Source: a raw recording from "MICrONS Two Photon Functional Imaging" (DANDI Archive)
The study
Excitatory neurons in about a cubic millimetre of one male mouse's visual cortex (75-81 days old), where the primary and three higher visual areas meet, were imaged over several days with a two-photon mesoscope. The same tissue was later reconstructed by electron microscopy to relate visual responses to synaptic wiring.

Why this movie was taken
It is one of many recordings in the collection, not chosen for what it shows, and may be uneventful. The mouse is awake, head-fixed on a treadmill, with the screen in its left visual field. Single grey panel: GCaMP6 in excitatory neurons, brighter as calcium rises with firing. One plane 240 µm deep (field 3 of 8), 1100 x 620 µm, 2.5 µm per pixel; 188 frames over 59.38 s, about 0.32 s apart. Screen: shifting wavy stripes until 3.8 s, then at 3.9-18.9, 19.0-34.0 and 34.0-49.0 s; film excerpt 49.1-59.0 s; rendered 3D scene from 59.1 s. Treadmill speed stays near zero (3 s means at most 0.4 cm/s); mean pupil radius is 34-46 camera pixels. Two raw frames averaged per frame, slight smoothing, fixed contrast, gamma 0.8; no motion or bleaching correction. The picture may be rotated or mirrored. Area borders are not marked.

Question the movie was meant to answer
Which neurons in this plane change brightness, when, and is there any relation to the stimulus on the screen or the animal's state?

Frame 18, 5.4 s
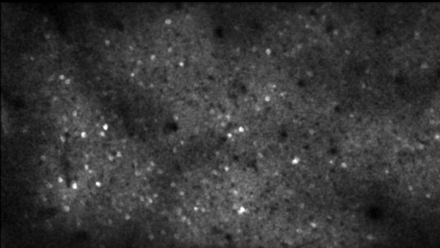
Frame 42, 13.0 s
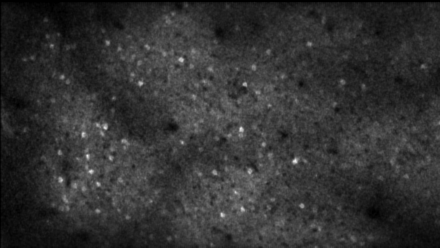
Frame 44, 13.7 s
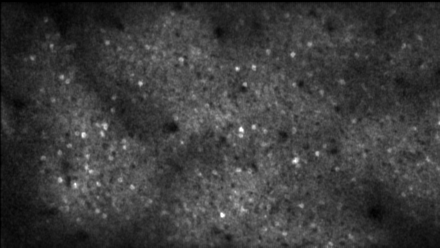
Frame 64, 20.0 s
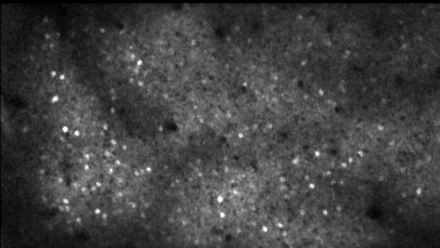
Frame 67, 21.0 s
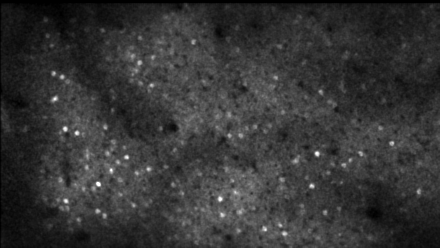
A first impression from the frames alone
Population activity may follow a similar time course within every 15 s stripe clip: early peak, trough, late recovery. The notes treated mid-clip surges as unrelated to the screen because no switch occurred. Re-timed from each clip's own start, they roughly line up. The early maxima at 8.6, 21.9-22.2 and 37.5 s fall about 4.7, 3 and 3.5 s into their clips. The lulls at 13.0, 27 and 40.3 s fall about 9, 8 and 6 s in. The later revivals (about 11 and again 15 s, 29.8 s, 44.1-45.1 s) include one near 10-11 s into each clip. If real, much of the apparently spontaneous surging would be stimulus-structured, or would reflect slow adaptation and rebound. An internal rhythm of about 15 s would look the same. This is a post hoc alignment of three clips, the trough times spread by nearly 3 s, and the first clip has more than one late peak.

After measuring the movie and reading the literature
Three-clip activity rhythm is whole-image brightness flicker
The pooled signal roughly rises and falls alike in three 15-second stripe clips, but it is a brightening and dimming of the whole image that the individual cells do not share once it is divided out, and its match to the clips is too weak to separate from chance.

The decisive test, averaging many stripe clips from the full scan, could not be run: there are three complete clips here and none in the five other movies. Stripe direction and contrast were not available either. The tests that could be run mostly came out against the claim.

What is seen: the pooled signals swing over seconds. Re-timed from clip start, 3 of 3 clips dip near 2.1-2.7 s, peak at 3.6-4.5 s, have their deepest trough at 6.0-8.7 s and recover by about 10-11 s. Each has three to five peaks.

What the swings are: the whole image brightens and dims by nearly one factor. It loads almost equally on 24 tiles (cv 0.06), static texture scales with it (slope 0.99), and dark vessel-like pixels follow. The usual soma-minus-neuropil measure inherits it: imposing this factor on time-shuffled cells reproduces the observed range of dF/F and of active-cell count. I had first taken those ranges as evidence for firing, and that was wrong. With the factor divided out, 10 of 526 cells show the shape in all three clips, as chance predicts (p=0.35), against 29 of 526 before. Individual cells do still flash: 520 of 526 spots, which were chosen for being variable, have a normalised 95th percentile above 1.5 times their median. Whether the common factor is shared neuropil calcium or laser, focus or blood is untested. If it is neural, dividing it out removes real signal too.

Is it tied to the clips? For: neuropil clip correlation 0.29, p about 0.01; spacing best at 15.0 s; shape tests p 0.004-0.019. Against: somata 0.20 and count 0.12 are not significant; neuropil p rises to 0.04-0.07 on small changes of analysis; the shape was chosen after seeing these clips, and its order occurs in about 30% of single random windows. The previous stripe clip's tail and the following film do not follow. True clip times pass in 0 of 5 other movies, while this movie's clip times, meaningless there, pass in 1 of 5. Pupil does not track it; treadmill correlations of 0.25-0.44 rest on near-zero speeds.

Could data preparation have made it? The movies use one fixed contrast and no bleaching correction, so display scaling should not. Two-frame averaging is too short. The one-minute excerpt does limit the test to three clips.

The paper's parametric clips are seeded noise with steady drift or equal direction periods, giving no obvious common envelope (inference). Nearest known result: coherent stimulus-independent neuropil fluctuation, PMC5519560. Nothing new is established. I give about 80% to a whole-image brightness fluctuation aligned by chance, and 7% to a novel clip-locked course.

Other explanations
1. Weak stimulus-locked or adaptation/rebound course in shared neuropil, about 8%. For: neuropil p 0.009-0.013, shape tests p 0.004-0.019, best neuropil spacing exactly 15.0 s; dividing out the common factor would also remove a truly shared neural signal, so it is not excluded. Against: held-out stretches fail; cells do not repeat (mean clip-to-clip r -0.036, matched population patterns no more alike); the 15 s stimuli as described have no shared slow envelope and the two repeats of a seed lie in different halves of the scan.
2. Internal rhythm near 15 s, about 5%. For: neuropil autocorrelation beyond 3 s is highest at 14.0-14.9 s. Against: only 0.20-0.23, and pooled somata and count peak near 28 and 21 s; three cycles cannot show a rhythm.
3. Optical or haemodynamic origin of the brightness factor. This is compatible with the main explanation and is not excluded; a 0.6 px shift sits near the 21.3 s lull.
4. Pupil or treadmill, about 5%: pupil r 0.13, -0.02, -0.09; treadmill r 0.25, 0.44, 0.34 (neuropil, somata, count), speeds <=0.4 cm/s, 20 bins.

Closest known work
PMC5519560 (opened), nearest: V1 neuropil fluctuations independent of the stimulus are coherent over at least 200 um, and neuropil responds to gratings more reliably than somata. Same: field-wide coherent signal that contaminates cells. Differs: brief gratings, no 15 s clips. 
PMC6510533 (opened): ongoing fluctuations persist during vision and exceed evoked responses (area PM: additive model 58% of variance, evoked alone 12%). Differs: widefield, brief stimuli. 
PMC11981942 (opened): Monet for tuning; no within-clip pooled course in passages read. 
PMC4537103 (abstract only): rebound after brief flashes. 
Left as new: nothing established.

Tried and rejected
My own first reading, that soma dF/F and active count change more than a uniform scaling could produce, is wrong: the pure-gain simulation matches both ranges. Neuropil after removing the soma average is not clip-locked (r -0.01, p 0.56). Uncorrected soma brightness is (r 0.26, p 0.018). Onset steps average 0.045 against a background sd of 0.078. No focal source: per-tile clip r 0.07-0.33. Pupil link in other movies inconsistent (r -0.68 to -0.04). Not run: full-scan stripe trials, regression on stripe direction or contrast, other simultaneously recorded fields (not available here).

